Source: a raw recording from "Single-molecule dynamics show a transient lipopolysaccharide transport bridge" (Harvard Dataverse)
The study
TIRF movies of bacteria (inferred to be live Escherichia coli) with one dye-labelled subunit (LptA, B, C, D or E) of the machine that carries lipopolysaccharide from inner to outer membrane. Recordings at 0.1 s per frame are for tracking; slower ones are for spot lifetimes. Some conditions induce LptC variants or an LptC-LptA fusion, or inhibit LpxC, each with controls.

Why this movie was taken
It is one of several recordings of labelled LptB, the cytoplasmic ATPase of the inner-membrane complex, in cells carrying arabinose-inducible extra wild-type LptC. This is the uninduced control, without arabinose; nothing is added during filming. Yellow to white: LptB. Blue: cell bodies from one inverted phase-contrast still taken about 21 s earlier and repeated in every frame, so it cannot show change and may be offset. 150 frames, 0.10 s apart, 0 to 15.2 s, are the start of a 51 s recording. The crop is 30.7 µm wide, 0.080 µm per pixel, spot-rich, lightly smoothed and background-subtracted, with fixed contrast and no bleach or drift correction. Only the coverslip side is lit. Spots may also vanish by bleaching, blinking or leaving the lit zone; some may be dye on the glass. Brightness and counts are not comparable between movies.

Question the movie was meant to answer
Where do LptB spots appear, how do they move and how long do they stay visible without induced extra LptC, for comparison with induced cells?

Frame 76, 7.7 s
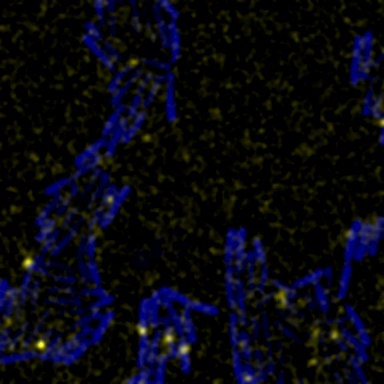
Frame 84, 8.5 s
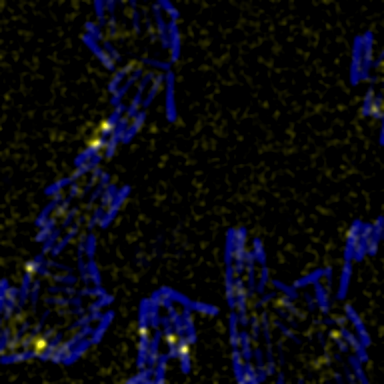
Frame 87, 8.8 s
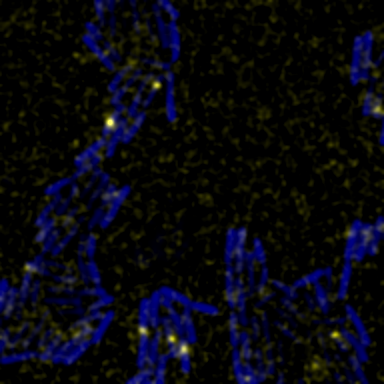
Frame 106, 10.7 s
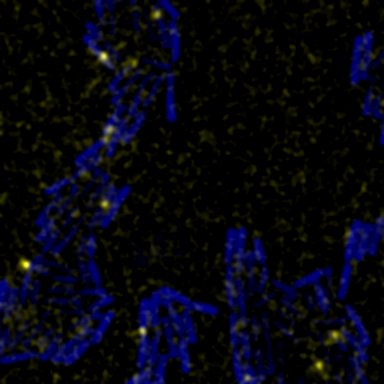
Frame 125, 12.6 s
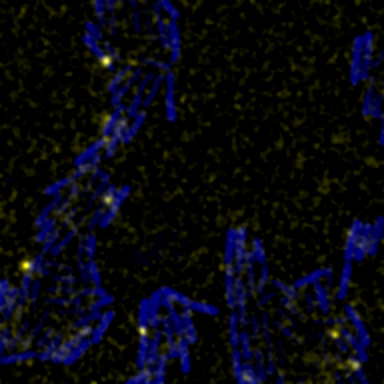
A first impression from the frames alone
LptB switches from mobile and flickering to still and steadily bright within one visit. Seen: the spot becomes distinct by 7.7 s, almost vanishes at 8.7 s, recovers by 9.1 s, moves about 0.5 µm one way to 9.5 s and about 0.6-0.7 µm back, then stops at about 10.0 s and keeps one site within about 0.1 µm to 15.2 s. In the displayed frames it does not go dark again after stopping, although it nearly vanished while mobile. Inference: capture of a mobile inner-membrane complex (LptB2FGC) by an LptA bridge would give a mobile-to-still switch, and the end of motion blur would make the spot steadier and brighter. Sticking to the glass, or a polar or outer-edge trap, would look the same, and the position just outside the phase outline makes this a serious rival. It is the clearest mobile-to-still switch in the excerpt.

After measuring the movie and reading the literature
A wandering LptB spot stops and stays put
One labelled LptB spot that was wandering at the edge of a bacterium stopped at about 10 seconds and stayed within about 30 nanometres of one place to the end of the clip; a temporary transport bridge could do this, but nothing in these movies tests that cause.

The decisive tests are missing: no movie here lacks LptA, and none marks LptA or LptD. What follows establishes a change in motion, not its cause.

LptB is the cytoplasmic ATPase of the inner-membrane complex that pushes lipopolysaccharide into a protein bridge to the outer membrane. A complex without a bridge should diffuse; one tied to an outer-membrane partner should be nearly fixed. The first reader saw one spot go from the first behaviour to the second.

That change is real for this one spot. It becomes distinct at frames 74-76, makes an excursion of about half a micrometre and back, and from frames 99-101 stays at one site to frame 150 with a scatter of 31 x 20 nm. Mean squared displacement grows with lag before the stop and is flat after it. No shuffle reached the change-point score, none of 1,600 one-state simulations paused for 50 frames, and other still spots did not jump.

Two descriptions need correction. The spot is steadier but hardly brighter: bright mobile frames already carry 88% of later flux, and the near-disappearance came while it was almost parked, so blur does not explain it. The site is at the outline's edge, not clearly outside.

Six switches in six movies were confirmed by eye, three in this movie and one in each of three uninduced sisters; three of the six release again. None was confirmed in the two induced movies. Several results count against a firmer claim. Only two of the six outlast the simulated null; shorter arrests can arise by chance in up to 9 of 200 tracks. Still spots occur in open field, and one uninspected release candidate lies off the cell mask. The detector does not support a comparison of conditions.

The data handling sets limits. The crop was chosen for spots and covers 15.2 of 51 s, so the end of the still state is cut off. Smoothing and saturation affect brightness, but cannot create a switch from 158 to 50 nm steps. Projection could hide motion along the viewing axis, though steady flux speaks against it.

I put envelope immobilisation of this spot at about 0.7 and bridge capture at about 0.4; a trap at the cell tip and glass sticking remain.

The source paper could not be opened. Its title announces a transient bridge, and a citing paper says LPS extends bridge lifetime in vivo. The nearest paper opened finds free and partner-confined TonB as a population mixture. This looks like behaviour the study was built to measure, not a new finding.

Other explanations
1. Trap at the pole or edge, not Lpt-specific (about 0.25). For: site at a cell tip or junction; the frame-62 flash about 0.1 µm away. Against: two main-movie events lie inside cell outlines. Not excluded.
2. Sticking to glass, or a dye or debris particle at the glass-cell contact (about 0.2). For: irreversible in the clip, at the edge; still spots in open field, main (56,18) and (203,63), 25-29 px from any outline; a release candidate in other2 (167,175) belongs to a track 37 px off the mask (not inspected by eye, and the mask can miss dim cells). Against: the mobile path overlaps the cell; LptB in an intact cell cannot touch glass (established knowledge).
3. Two emitters (about 0.07). For: dip at frames 99-100. Against: the track walks into the site over frames 95-99; fluxes match to 12%.
4. Diffusion along the viewing axis on a side wall, still only in projection (about 0.03). Steady flux argues against it.
5. Drift, jump or splice (<0.02): other still spots stay put.
6. Chance pause of one-state diffusion (<0.02 for this spot; 0 of 1,600 simulations). For shorter arrests it is not excluded: 12-frame arrests appear in up to 9 of 200 simulated tracks.

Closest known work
Nearest opened: PMC5147803, passages: single-molecule tracking of TonB and FepA in live E. coli. TonB splits into a freer part and a part confined like its outer-membrane partner. Same: inner-membrane protein apparently slowed by an outer-membrane partner. Differs: another system, inferred from a population mixture, not a switch within one track. What is left as new relative to it: a time-resolved switch of one LptB spot, which the unopened source may already contain.
Source paper PMC10842706, NOT opened: same protein and data; transient bridge in the title.
PMC12498426, opened at passages: cites the source for LPS binding stabilising the bridge and extending its lifetime in vivo; its own data are in vitro NMR and ATPase.
PMC7066135, opened at passages: mobile and wall-bound Pal, mobilisation and capture by Tol; outer-membrane lipoprotein.
PMC8727689, PMC12706146, PMC12738788, PMC13742822, PMC10794137: opened at search words or abstract only; no single-molecule tracking found there.

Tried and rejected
Motion blur as the cause of dim frames: rejected. Location outside any cell: not supported. Drift or jump: rejected. One-state diffusion: rejected for a 50-frame pause only.
Counts by condition (3, 3, 5, 6 uninduced versus 1, 2 induced): not used. The detector gives false arrests in 0 to 9 of 200 simulated tracks depending on D, and kymographs show errors such as other3 (26,62), still throughout, and other8 (303,148), which appears already still.
Cell-free tracks as a glass control: inconclusive; the mask misses dim cells, and one release candidate falls off the mask.
Local registration: failed.
Not run: inspection by eye of all candidates, and outline distances for the events in the other movies.

